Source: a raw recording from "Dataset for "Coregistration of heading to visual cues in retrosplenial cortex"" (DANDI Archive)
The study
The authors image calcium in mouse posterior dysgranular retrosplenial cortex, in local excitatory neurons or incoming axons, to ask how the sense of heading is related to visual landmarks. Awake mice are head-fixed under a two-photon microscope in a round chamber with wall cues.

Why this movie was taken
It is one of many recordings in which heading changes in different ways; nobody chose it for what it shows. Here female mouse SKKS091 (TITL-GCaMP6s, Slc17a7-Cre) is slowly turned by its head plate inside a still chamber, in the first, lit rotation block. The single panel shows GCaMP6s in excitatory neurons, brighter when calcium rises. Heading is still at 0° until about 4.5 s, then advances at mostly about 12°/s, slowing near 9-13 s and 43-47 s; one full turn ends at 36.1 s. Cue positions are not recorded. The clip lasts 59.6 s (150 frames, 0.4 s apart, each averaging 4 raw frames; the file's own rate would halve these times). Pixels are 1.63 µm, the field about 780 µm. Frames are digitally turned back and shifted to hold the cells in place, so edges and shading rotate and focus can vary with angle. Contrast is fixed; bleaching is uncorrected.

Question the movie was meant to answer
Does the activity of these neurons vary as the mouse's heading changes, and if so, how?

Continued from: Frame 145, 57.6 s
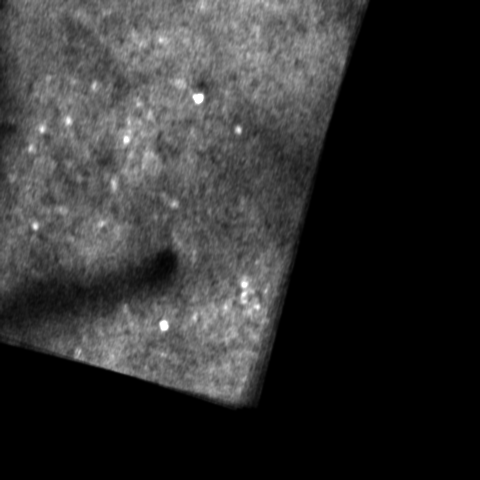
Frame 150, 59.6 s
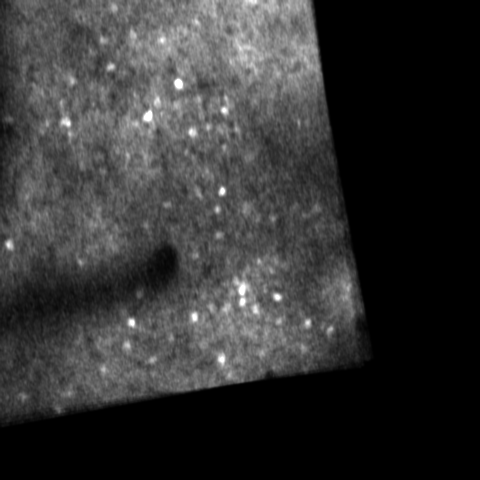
Another broad turnover of visible excitatory neurons, as the mouse turns from about 227° to 255°, is probably mostly a depth shift. The soma brightest beyond the vessel drops by 58.0 s and is almost gone by 58.4 s, faster than GCaMP6s usually decays. About a dozen others appear across mid-field between 58.4 and 59.2 s while the vessel shadow stays put. A similar swap occurred at a broadly similar heading on the first lap, which fits an angle-dependent plane, although tuned firing would recur too.

The neuron beside the dark hole and its neighbour about 80 µm away fade after 58.8 s and have lost most of their signal by 59.6 s, in the same turnover, so the ends of their signals cannot be read as the end of firing. In the cluster near the moving edge, one neuron brightens steadily to match a partner about 25 µm away by 59.2 s, then both weaken. Calcium entry or local refocusing could explain this.

Calcium signals thus vary with heading, but this clip alone cannot separate heading tuning from cues, turning or depth.

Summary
Retrosplenial excitatory neurons are thought, from other work, to combine visual input with head-direction signals. GCaMP6s reports their firing through slowly decaying calcium. At rest (0-4.5 s), a sparse minority of cells was bright and a few showed clear calcium transients without any turning. At turn onset a close central pair brightened in one 0.4 s step (5.2 s), an edge neuron lost most of its signal within two seconds, and the brightest pair declined more slowly. Staggered rises followed around 8.8-12 s. By 14 s the somata had nearly vanished, leaving neuropil until about 20 s, when cell bodies returned and active sets turned over as the mouse completed the recorded lap at 36.1 s. A far-field neuron brightened strongly near 0° and held to 39.2 s. Somata were lost again by about 43-44 s and returned around 53-55 s, at broadly similar headings. This recurrence, with abrupt exchanges of many somata around stationary vessel shadows, points to imaged depth changing with angle. Firing probably varied as well, but much of the turnover was optical, and silence could not be inferred when cells disappeared.

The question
The movie answers this only partly. Somatic calcium signals do vary with heading, and several changes probably reflect firing: the central pair rising at turn onset (5.2 s), a neuron rising while neighbours faded (10.4-12 s), and the far-field neuron brightening near 0° (36.0-38.0 s). Some signals seem to repeat: somata in matching positions brighten in the same order at 10.4-12 s and 39.6-41 s. Others do not: the central pair was weak on the second lap. Heading tuning is not demonstrated. The frames at 17.6 s and 50.0 s, from different laps but similar headings, both show neuropil almost without somata, so depth can recur with angle and mimic tuning. Abrupt group losses of signal also occur in this mouse when only the chamber turns, so not every shift need come from head rotation. From about 9 s the recorded heading falls 25-30° behind the rotation of the tissue, whereas in another turning record of this mouse the two agree within a few degrees. Absolute headings after that are therefore uncertain. With one full lap, a partial second and unknown cue positions, heading, passing cues, turning and arousal remain inseparable. The missing headings cannot be read as inactivity.

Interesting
1. Near 96-99°, one soma faded while heading barely changed (44.4-46.4 s) and partly recovered when turning resumed (47.2 s). Its firing may depend on turning speed or visual motion; in other work vestibular input dominates retrosplenial coding of angular head velocity and vision sharpens it (PMC8823706). Confidence is low to moderate, from one cell near the moving edge, with neuropil dimming in parallel. Repeated stops at several headings, in light and darkness, would test this.

2. Close neighbours, roughly 25-60 µm apart, often brightened at different times (such as 28.0-34.8 s), which could mean that differently tuned cells are intermixed. Confidence is low, because local tilt can imitate it: one pair 23 µm apart and a pair in the same place on the next lap faded in the same order (22-24.4 s and 55-56.4 s), as a sweeping plane would produce. Volumetric imaging with a calcium-independent structural marker would separate tuning from depth.

3. Two somata bright at 54.8-56.0 s, one beside the vessel shadow and one beside a small dark hole, were nearly dark at the same rotation on the first lap (22-23 s), although nearby landmarks and some neighbours were in view both times. Angle-dependent depth alone explains this poorly, so their firing probably differed between laps, through cues, arousal or history. Confidence is moderate, because a slightly different focus is possible. More laps in both directions, with cell registration and cue rotation, would show which responses repeat.

